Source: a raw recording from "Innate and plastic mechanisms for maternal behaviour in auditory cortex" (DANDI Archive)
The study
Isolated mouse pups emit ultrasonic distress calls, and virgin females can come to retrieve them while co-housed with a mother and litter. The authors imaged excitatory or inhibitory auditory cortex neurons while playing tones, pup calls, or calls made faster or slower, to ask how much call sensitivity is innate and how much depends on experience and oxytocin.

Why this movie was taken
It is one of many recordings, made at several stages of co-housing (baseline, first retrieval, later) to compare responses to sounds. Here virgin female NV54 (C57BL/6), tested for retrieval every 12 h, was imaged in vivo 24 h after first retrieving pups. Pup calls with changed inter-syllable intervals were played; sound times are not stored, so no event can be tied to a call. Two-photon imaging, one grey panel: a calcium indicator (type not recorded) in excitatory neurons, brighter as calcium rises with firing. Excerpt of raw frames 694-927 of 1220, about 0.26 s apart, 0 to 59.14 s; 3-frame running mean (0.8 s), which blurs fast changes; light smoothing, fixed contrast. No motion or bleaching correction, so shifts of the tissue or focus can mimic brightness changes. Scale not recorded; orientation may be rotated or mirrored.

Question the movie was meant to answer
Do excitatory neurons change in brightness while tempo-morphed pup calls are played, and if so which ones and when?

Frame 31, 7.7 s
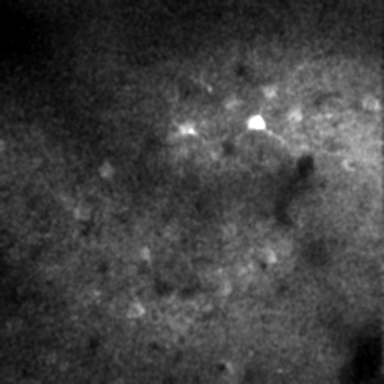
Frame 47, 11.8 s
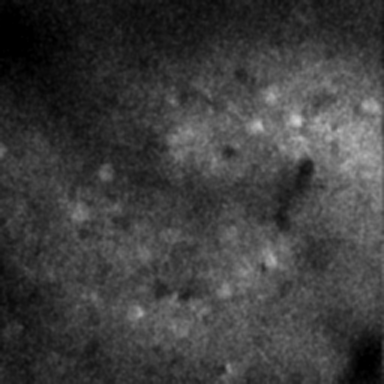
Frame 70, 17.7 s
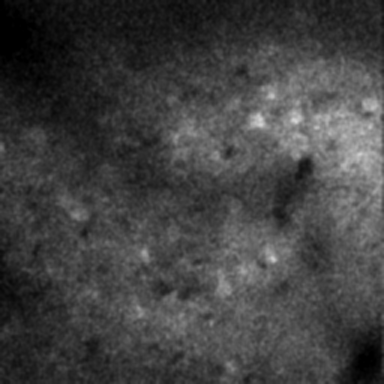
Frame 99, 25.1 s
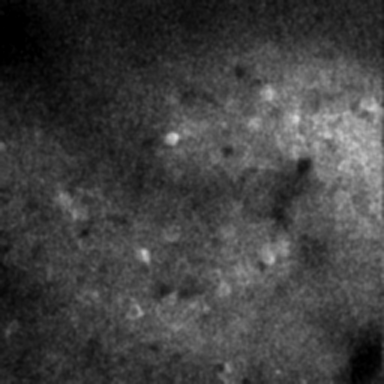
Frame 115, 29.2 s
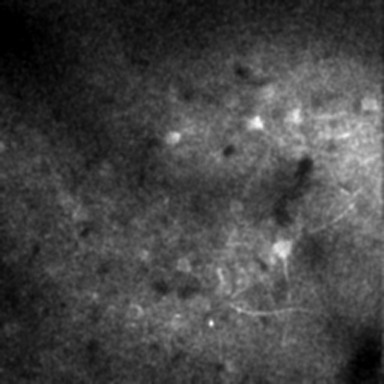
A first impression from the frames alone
Two neuron groups alternate roughly out of phase on a shared cycle of about 10 s, with one skipped turn. Seen: the upper-patch neuron flares near 7, 18, 29, 37.6 and 48.5 s. The elongated and far-left neurons light together near 12.8, 23.8, 34 and 55-56 s, so each group tends to fire about midway between the other's bursts. The pair stays dim when its turn is due near 43-45 s. The outer-edge and top neurons burst then instead, and the pair returns about two cycles after 34 s. The notes describe each rhythm but not their alternation or the substitution. Inference: a repeating sound schedule with two preferred stimuli or phases could produce this, as could a slow internal alternation between assemblies. The upper-patch reload at 53.5 s, close to the other group's phase, breaks a strict rule. There are few cycles, and the events were selected by eye.

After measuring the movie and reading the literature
One neuron follows a recording-locked clock; alternation unproven
One brain cell in this mouse lit up about every ten seconds in step with what is probably the sound-playing schedule, but the two cells said to take turns with it did not do so in a second recording of the same cells.

What failed first. No sound log or silent recording exists here, so nothing can be tied to a call directly. The alternation also fails when its cells are not chosen by eye: among nine active cells in this movie, one as antiphase as these arises by chance with p=0.17. 

The bursts themselves are real. The upper neuron rises at 6.9, 17.7, 28.9, 37.4 and 48.4 s; the elongated and far-left neurons rise together four times, near 12, 23, 34 and 55 s, and not at 43-45 s. Extra events at 3.6, 14.8 and 53.3 s break the rule. Tests on the chosen cells give p from 0.002 to 0.13.

A second recording of the same field, rec_15981109, decides most of it (image match r=0.95). The upper neuron's rises start within 0 to 7 frames of a multiple of 40 raw frames in 12 of 12 cycles over the two recordings (12 of 14 onsets). It jumps at 11 of 11 measurable multiples and falls at 10 of 11 midpoints. The best joint period is 40.04 frames, 10.24 s. A free-running rhythm should not restart at the same frame in separate recordings. One of 80 regions in another mouse, NV36, locks to the same phase, in 6 of 6 cycles. A spot in this mouse's baseline movie also does, but lies at the upper neuron's registered position and may be the same cell. NV50 and the tone recording show none. I infer that the clock is call presentation; a scanner-linked cue is not excluded.

The partners do not repeat. In rec_15981109 the elongated neuron's onsets are scattered, with its largest burst coinciding with the upper neuron's, and the far-left neuron has one detected event. Against my reading, the far-left trace there is still negatively correlated with the upper neuron (r=-0.44, p=0.022), from a weak trace with that single event. A 20-frame population effect in the main movie (p=0.004) also hints at a 5 s clock, but does not repeat there.

Processing: the 3-frame mean and smoothing blur onsets by about a frame and cannot create a 40-frame phase shared by separate files. Display clipping hides the upper neuron's true peaks. The 59 s excerpts limit each file to about six cycles, which is how four coincidences can look like alternation.

So one neuron follows a recording-locked schedule; two alternating groups, and a 'substitution' at the skipped turn, are not established. The nearest paper opened describes sparse, highly call-responsive neurons in this cortex. The source paper could not be opened. Only the inferred trial clock is left as useful.

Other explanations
1. Slow internal alternation between assemblies. For: uncorrected antiphase in main, and the negative U-L correlation in rec_15981109. Against: U's phase is fixed to the frame count in both recordings, 12 of 12 cycles. About 0.04.
2. Two sounds alternating every 20 frames, with E/L on the other one. For: population onsets in main favour period 20 (p=0.004); U's 53.3 s reload is at phase 22. Against: rec_15981109 p=0.68; baseline p=0.026 but at another phase; E/L have no regular midway jumps in rec_15981109. Its call set may differ. About 0.08.
3. Delayed or offset response about 5 s after the call. For: phase in main. Against: late for an offset response to a call of a few seconds (inference); absent in rec_15981109. About 0.05.
4. E-L shared drive unrelated to U. For: r=0.53 in main. Against: r=0.33 with no joint events in rec_15981109. About 0.2, compatible with the main explanation.
5. Artefact. Motion or focus: small shifts, distant cells, dendrites visible; under 0.02. The clock could be a non-sound cue tied to acquisition, such as scanner or shutter noise; it is not excluded, about 0.07.

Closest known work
Nearest opened: PMC5830453 (passages), heterogeneous and sparse A1 responses to pup calls with a subpopulation highly responsive to USVs. Same: a strongly driven cell among weak neighbours, as U appears. Differs: patch recording under anaesthesia, no alternation. What is left as new: only an inferred 40-frame trial clock for these files, no biological finding.
PMC11538960 (passages): in young mice, cells answering the same sounds have correlated spontaneous activity; like the possible E-L pair, not antiphase.
PMC12685297 (passages): different ensembles answer repeats; stimulated cells suppress co-tuned ones; holographic stimulation, no 10 s alternation.
PMC10372447 (passages): clusters of correlated L5 neurons; no alternation in the passages seen.
PMC8673837 (passages): offset responses, relevant to rival 3.
PMC8387235 (passages): same laboratory topic, call responses rise with co-housing; not imaging of alternating cells.
PMC2214813 (abstract only): sparse responses in awake cortex.
PMC7677212: source, not openable.

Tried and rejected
Uncorrected antiphase tests are nominally positive for L and the pair; the version allowing for choice of cell is not (p=0.17 in main, 0.46 in rec_15981109). In rec_15981109 the most antiphase cells are other cells, and E lies on U's side (index -0.45); L has too few onsets to enter. Population periodicity at 20 and 40 frames: the 20-frame effect in main does not repeat in rec_15981109. Fold profiles between the two recordings: U r=0.98 at zero shift, E -0.25, L 0.13, other ROIs about 0.02, so the measure finds the visible case and fails for E and L. Rechecking the baseline locked cell: local registration (-10,+10 px) puts it on U's position, and it looks like a small spot rather than a full soma, so it is not counted as an independent cell. A check failed with a coding error and was rerun as a check.

